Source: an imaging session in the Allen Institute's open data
# Inhibitory neurons of visual cortex keep signalling a still image while the mouse's performance collapses

Inhibitory neurons are often described as indiscriminate: they pool the activity around them and return a general brake. In this hour from one mouse, they carried a lasting signal of a motionless picture. Two in five distinguished between two gratings with the same orientation, apparently by where the bars fell, and the difference lasted as long as the picture stayed up. The signal had an odd gap. It was always clear for horizontal bars, but became clear for vertical bars only in the second half of the hour, when the mouse was running.

The mouse also changed its mind. It worked for water for 25 minutes, stopped, and later ran for nearly half an hour, licking again but catching few changes. A superficial set of interneurons followed this upheaval closely. Another set hardly registered it and went on reporting each change of the picture.

## The circuit and the experiment

The upper layers of primary visual cortex contain several families of inhibitory interneurons. From other work, parvalbumin (PV) cells mainly inhibit the cell bodies of excitatory neurons, and somatostatin (SST) cells their dendrites. VIP cells mainly inhibit other interneurons, and neurogliaform cells spread slow inhibition near the surface. Here all the families carried the calcium indicator jGCaMP8s, so any assignment of a cell to a family is a guess.

The Allen Institute recording covers 734 interneurons in an adult female mouse, in eight planes 400 µm wide and 41 to 275 µm deep, each imaged about 11 times a second. A few possible duplicates between planes are left out. Activity is given as a percentage of baseline fluorescence. The tissue drifted by no more than 1.5 µm in depth from start to finish.

The mouse was at an early stage of learning to detect changes. A stationary grating stayed on the screen for a median of 9 seconds, then switched directly between horizontal and vertical, 287 times in all. A lick within a second earned water, licking too early postponed the change, and 18 changes came with free water. Each orientation came in two versions, here called A and B, half a turn apart. Such a turn keeps the orientation but can move the light and dark bars. The images were not available, so the bar positions are inferred, and "horizontal" and "vertical" follow the usual convention for the recorded angles.

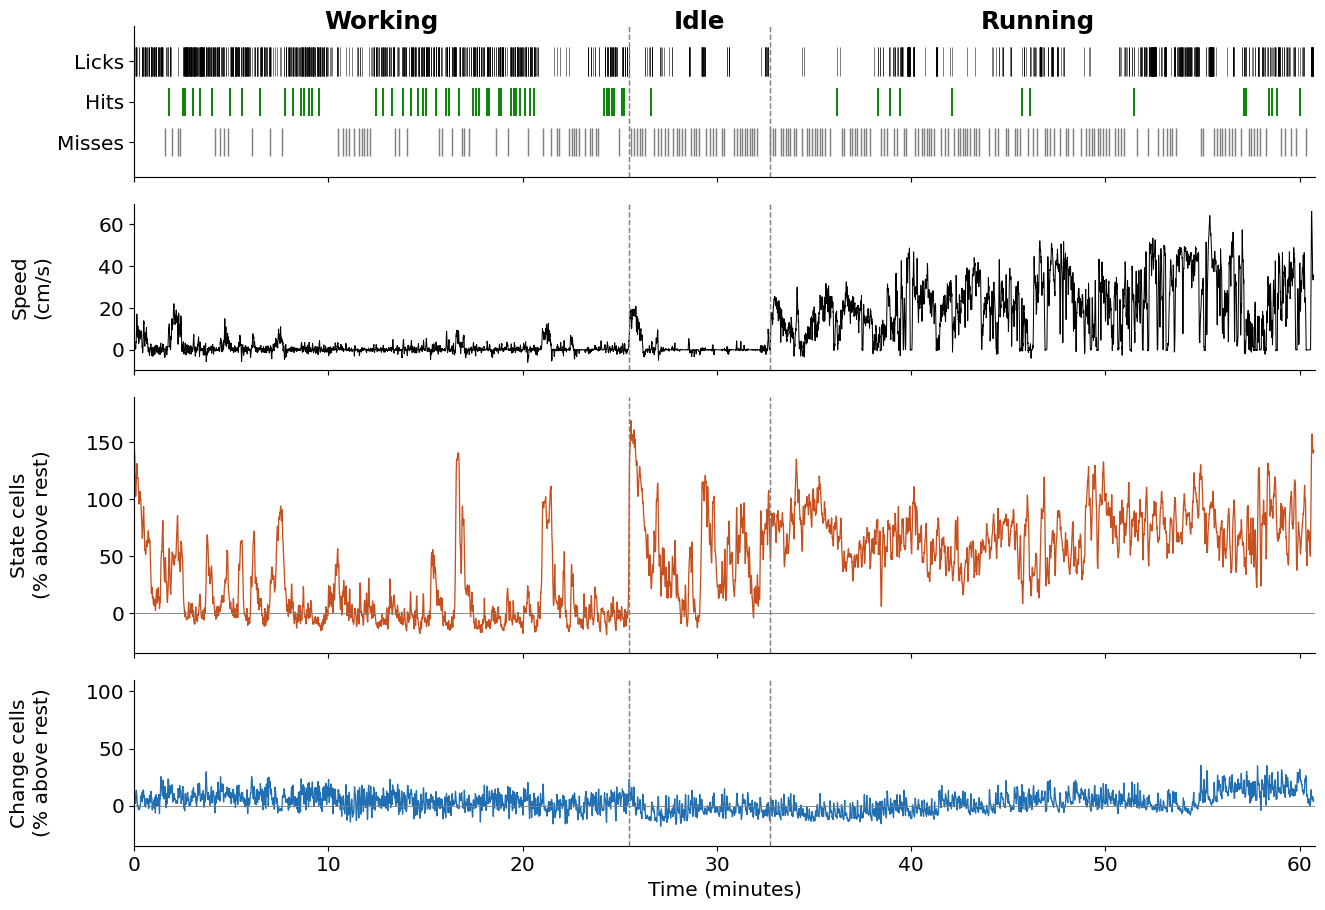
The hour had three periods, in which running, thirst and elapsed time cannot be separated. While working, the mouse mostly sat and caught 49 of 97 changes. That is modest skill, since its habitual licking would have caught about 27%. From minute 25.5 it was idle and caught 1 of 38. From minute 33 it ran 82% of the time, averaged 22 cm/s, and caught 14 of 134, no more than chance. After minute 51 it licked as often as it had while working, yet caught only 7 of 37. The two lower traces show groups of interneurons described in findings 3 and 4.

## 1. Interneurons keep signalling which still pattern is on the screen

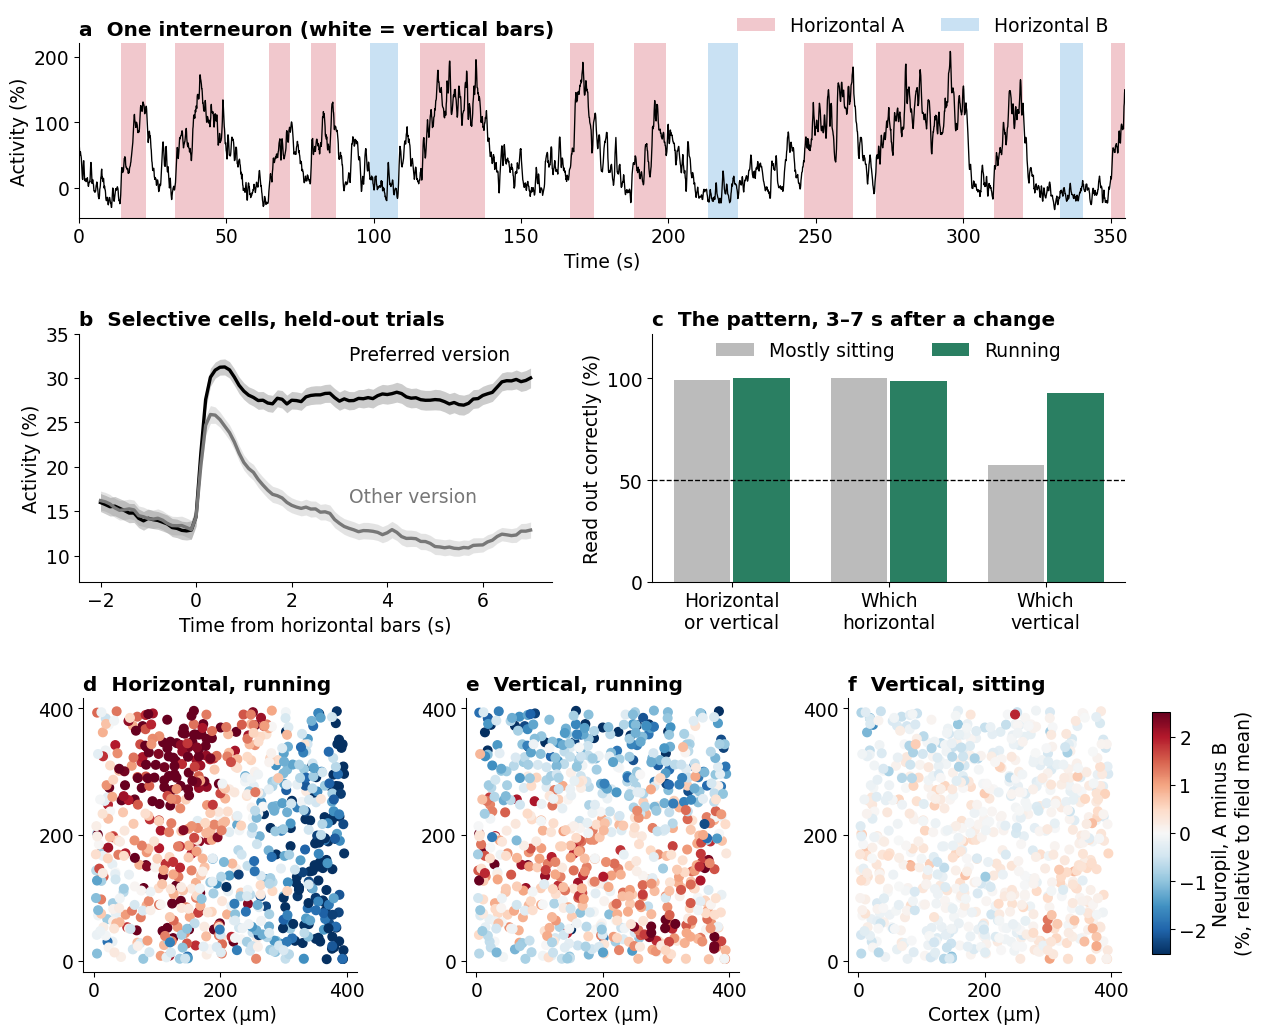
Three to seven seconds after a change, 309 cells (42%) were more active for one orientation than the other, most of them (237) for horizontal. More surprisingly, 284 cells (39%) distinguished horizontal A from horizontal B, even allowing for running, reward and slow drift. With the labels shifted to the wrong trials, never more than 13 cells did so. Panel a shows one of the clearest: it stays active throughout A and is nearly silent during B. The population identified the version on all 143 horizontal presentations when tested on trials it had not been fitted to.

Most of this selectivity emerges as the first response fades (panel b). Selective cells began near 14% and jumped for either version, to 30% for the preferred one and 25% for the other. Five to seven seconds later, the preferred version still held them at 28%, while the other had let them fall to 12%. The gap was undiminished after 15 to 20 seconds in the 20 presentations that lasted that long. It took 1.2 seconds to reach half its size but only about half a second to halve when the pattern changed, so a sluggish indicator is unlikely to be the whole explanation. It developed in the same way on trials without licks.

The preference was laid out across the cortex. The neuropil, the mesh of inhibitory axons and dendrites between the cell bodies, leaned towards A on one side of the field and towards B on the other (panel d). This gradient pointed the same way, within about 30 degrees, in all eight planes. Cell bodies followed it loosely: selective cells within 50 µm of each other agreed in 68% of pairs, against 53% for cells over 200 µm apart. They were not simply borrowing light from the neuropil, because 301 cells were selective with its contribution removed.

The probable mechanism is the cortical map of visual space. A stationary bar or edge lies over one strip of cortex, and interneurons that pool local input inherit whatever lies over their strip. On this reading, a steady scene sets up a steady landscape of inhibition. It need not involve memory, as the pattern was always in view, and small eye movements may keep refreshing it.

## 2. The signal for vertical bars becomes clear only in the running period

Before minute 33, the population told horizontal A from B on 100% of presentations. It told vertical A from B on only 58% of 73, within the range of chance. In the running period, the vertical score rose to 93% of 71 (panel c). The number of individually selective cells went from none to about 135. A map also appeared in the neuropil, with its axis about 60 degrees from the horizontal one (panels e and f). Two crossing maps are what bars of two orientations should draw on a map of visual space.

Any early vertical signal was faint: with fluctuations shared with the neuropil removed, most readouts still scored only about 60%. Nor is running established as the cause, because it coincided with the second half of the session. Within that half, a readout was right on 12 of 14 presentations below 10 cm/s, little worse than the 95% at higher speeds. The few early presentations with movement stayed at chance.

A general increase in visual gain fits poorly, since the horizontal signal was the same size in both halves. My guess is that gaze is responsible. The rapid eye movements of head-fixed mice are almost entirely horizontal (Zahler and colleagues, 2021, PMC8747496). A sideways shift leaves horizontal bars where they were on the retina but can exchange light and dark vertical bars. If gaze wandered during sitting and settled during running, this pattern would follow. One result goes against it: wandering gaze should make responses to vertical bars more variable from trial to trial than responses to horizontal bars, and overall they were not. No eye positions were available to settle the matter.

## 3. The more a cell follows running, the less it answers a change

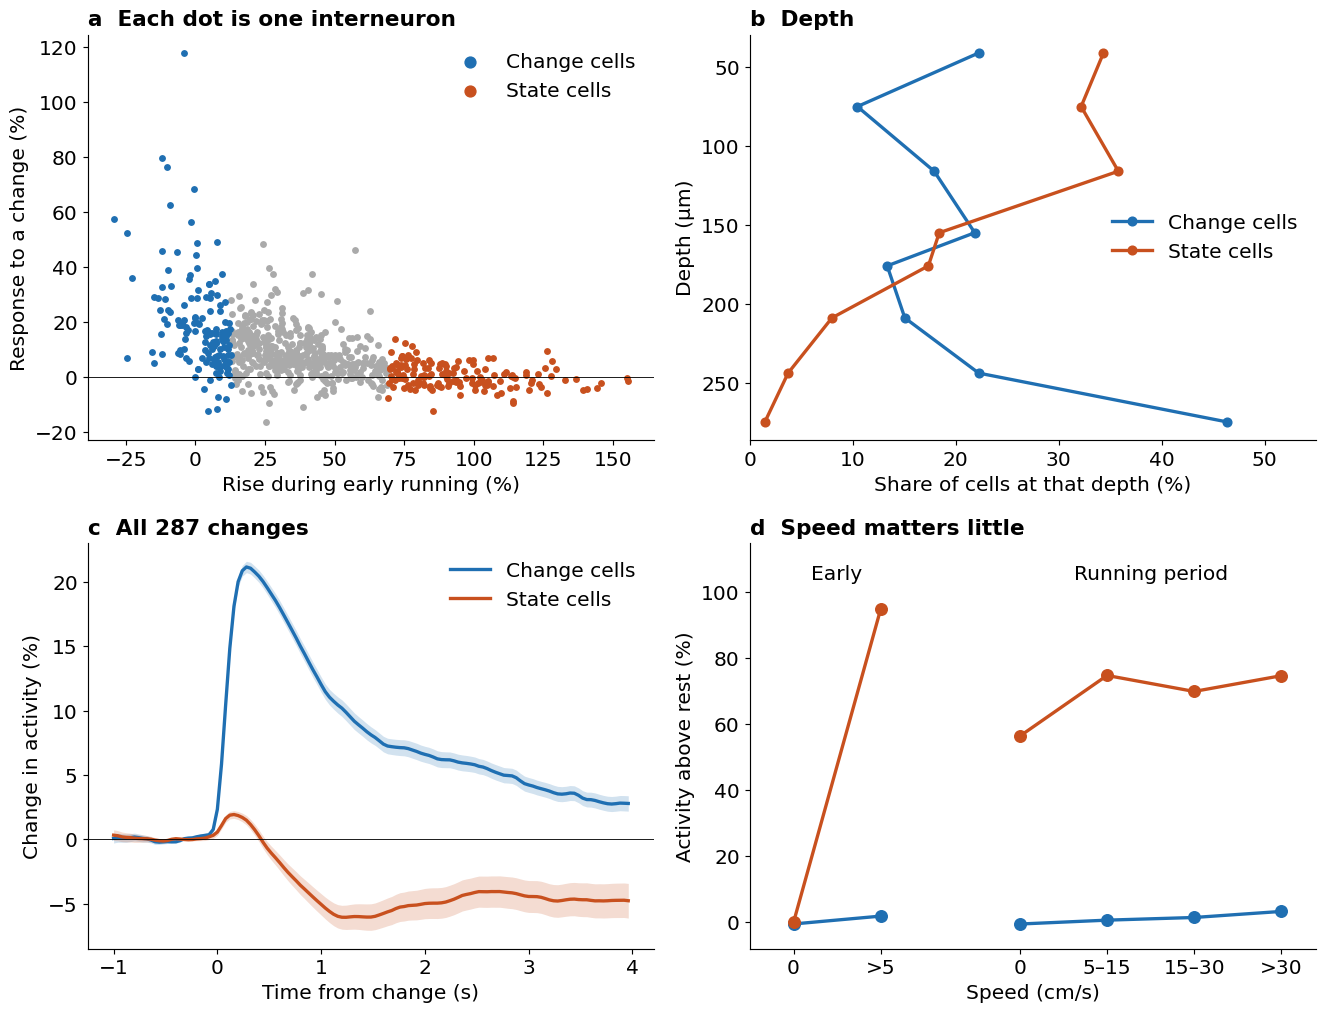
A change produced a brief burst of inhibitory activity. It reached half height in about 70 ms, peaked near 0.3 seconds and had halved by 0.8 seconds. In all, 524 cells (71%) were excited and 81 (11%) suppressed. Sham changes, with the picture left as it was, produced nothing.

Running also recruited most cells. During the short runs of the first 33 minutes, 70% of cells rose by more than a fifth above rest, and only 7% fell. Cells largely kept their order during the later, sustained running (correlation 0.80).

These two sensitivities traded off against each other (rank correlation −0.60; panel a). The cells form a continuum, but its ends are worth naming. The fifth most raised by early running are the "state cells", and the fifth least raised are the "change cells", 147 of each. Although defined by running alone, change cells answered a change with a 19% rise over the first 0.6 seconds. State cells averaged 0.4%, with a small blip followed by a dip (panel c). This was not a ceiling imposed by running: when the mouse was still, the figures were 19% and 2%. The trade-off held within every plane.

State cells were superficial. They made up 34% of interneurons down to 116 µm and 3% at 244 µm and below. Change cells occurred at every depth and made up 46% of the deepest plane (panel b). State cells were not blind, however. Their dip belonged to vertical bars, which lowered them by 13% after one to two seconds, whereas horizontal bars raised them by 3%. A third of them carried the slow distinction between the horizontal patterns, about the same share as among change cells.

Molecular identity is the likely basis. Bugeon and colleagues (2022, PMC9279161) found that VIP, Lamp5 (including neurogliaform) and Sncg interneurons are on average more active during running, whereas PV basket cells favour rest. High-contrast gratings also tend to suppress VIP cells (Millman and colleagues, 2020, PMC7591255). State cells are therefore plausibly VIP and layer 1 types, and change cells plausibly include many PV cells.

## 4. State cells follow the mouse's state more than its speed

State cells behaved little like a speedometer. In the running period they sat 75%, 70% and 75% above rest at slow, medium and fast speeds (panel d above). During the mostly brief pauses they remained 56% above rest, though slow drift in fluorescence could contribute to these levels. Change cells stayed within about 3% of rest at all these speeds.

The state cells' largest surge, by a small margin, came as the mouse stopped working. At minute 25.5, some 13 seconds after the last change on the screen, they climbed to a peak 175% above rest. The mouse ran for about 40 seconds, at only 12 cm/s. Nothing in the task record explains the event. Earlier surges had subsided and work had resumed, but after this one performance never recovered. Even when the idle mouse had been motionless for three seconds, state cells averaged 21% above rest, against 4% below during equally still moments of work. The cells that rose most with running also rose most in this idle stillness (correlation 0.76), which would be an odd outcome of a shift in focus.

These cells were thus quietest while the mouse was doing its job. Within the working period, it caught 22 of 33 changes when their preceding activity was lowest and 9 of 32 when it was highest. Yet they added no prediction beyond wheel movement, recent licking and the previous trial's outcome. They reflect the condition in which the mouse misses, with no evidence that they cause the misses.

The probable driver is arousal, carried by a neuromodulator such as acetylcholine or noradrenaline, which can stay elevated after movement stops. Without pupil measurements, this remains an interpretation, and a startle at minute 25.5 is only a guess.

## 5. Missed changes still reach the cortex, and the legs

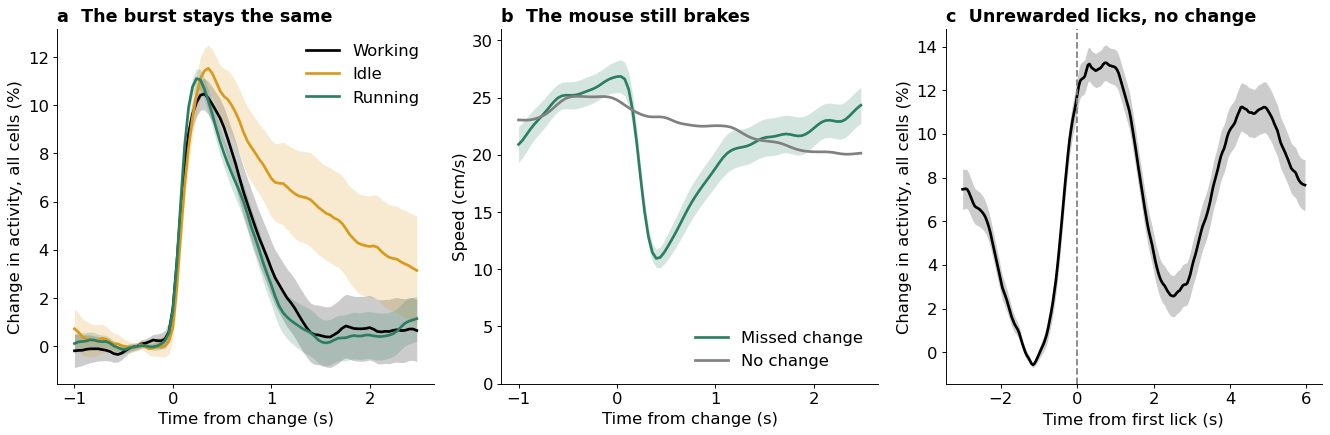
The mouse's success fell from 51% to 3% and then 10%, but the burst after a change kept its height. Averaged over all cells, it was 9.0% while working, 9.7% while idle (when it faded more slowly) and 9.0% while running (panel a). Much the same cells carried it, with correlations of 0.83 to 0.91 between periods. Running raised the level from which the burst started and left its height alone. This differs from the amplified responses reported for some interneurons during running, an effect known to depend on cell type and stimulus (Dipoppa and colleagues, 2018, PMC5946730). Within the working period, the first 0.3 seconds of the burst were somewhat larger before hits than misses (8.7% against 6.5%), a marginal difference that preparation to lick could explain.

The running mouse also showed that it had registered many of the changes it missed. On 71 changes that found it running and drew no lick, it began to brake within about 0.15 seconds. Its speed fell from 27 to 11 cm/s by 0.4 seconds (panel b). It at least halved its speed after 51% of these changes, against 14% of comparable moments without a change.

The failure therefore probably lay in motivation or in linking the change to a lick. In keeping with this, the running mouse left all seven free rewards before minute 51 untouched for about five seconds or longer. The braking resembles the innate arrest that sudden light evokes through the superior colliculus (Visser and colleagues, 2024, PMC11290320), though it could be a remnant of the learned approach to the spout. The size of the cortical burst did not predict its depth (rank correlation −0.03).

## 6. A fidget stirs the interneurons about as much as a new picture

While working, the mouse tried the spout about every 4.4 seconds. In 152 unrewarded bouts of licking, well away from any change, the interneurons rose by 12% from the preceding lull (panel c above), ending about 6% above their working average. A change arriving in a similar lull also raised them by 12%. The licking pulse raised 628 cells (86%) and lowered 23, and it included both state and change cells. With the mouse's repeated attempts, the whole inhibitory population rose and fell in a slow rhythm.

The pulse reached half height 0.36 seconds before the first lick, at nearly the same moment as a small movement of the wheel. Thirty-eight wheel twitches without licking produced a pulse of the same size in much the same cells (correlation 0.80). Its resemblance to the visual burst was much weaker (0.31). So the pulse belongs to starting a movement, and needs neither licking nor water; in the running period, licking added only 3%. Displacement of the brain is an unlikely main cause, because almost all cells moved in the same direction and larger wheel movements did not give larger pulses.

A widely broadcast motor or arousal input is the likely source, perhaps with a visual part. Change cells gave larger pulses in front of vertical bars than horizontal ones (14% against 10%), while state cells showed no clear difference. That would be expected if fidgets came with sideways eye movements, but half the difference came from a lower starting level, so it is weak support for the gaze account in finding 2.

## 7. State cells fluctuate as a group, only loosely tied to change cells

Apart from their average responses to the gratings, pairs of interneurons fluctuated together with a mean correlation of 0.25 during work and 0.13 during running. Shuffled in time, they gave zero. The sharing was very uneven. In the running period, which played no part in defining the groups, pairs of state cells correlated at 0.39 and pairs of change cells at 0.15. Mixed pairs correlated at −0.03, but opposing slow trends hid a shared quick component. Over spans of a few seconds, the two groups' averages rose and fell together, correlating at 0.34 during running and 0.50 during work.

The state cells' coupling survived allowance for running and licking (0.36), and for neuropil (0.36). It weakened little with distance, from 0.42 within 100 µm to 0.36 beyond 300 µm. Group membership thus mattered far more than proximity. The groups also kept different time. During work, the state cells' joint fluctuations persisted for about 15 seconds and those of change cells for about one. During running, slow trends aside, the contrast shrank to 4 seconds against 1.4.

The pattern of which cell goes with which was similar in work and running (correlation 0.62). It also appeared in the 39 seconds without a grating at the start and end of the session. Those seconds matched the task pattern at 0.42, close to the 0.47 for equally short stretches with a grating. This is a thin sample, but it suggests that the groups do not need the stimulus to hold together.

The simplest account is two sources of drive, mixed in different proportions in each cell, on top of the movement pulses that nearly all share. One is slow, spans the field and is strongest near the surface. The other is fast and visual. In this mouse, the first changed profoundly when performance collapsed, while the second went on announcing every change. Whether that division holds in other mice, or survives further learning, is beyond what one session can show.

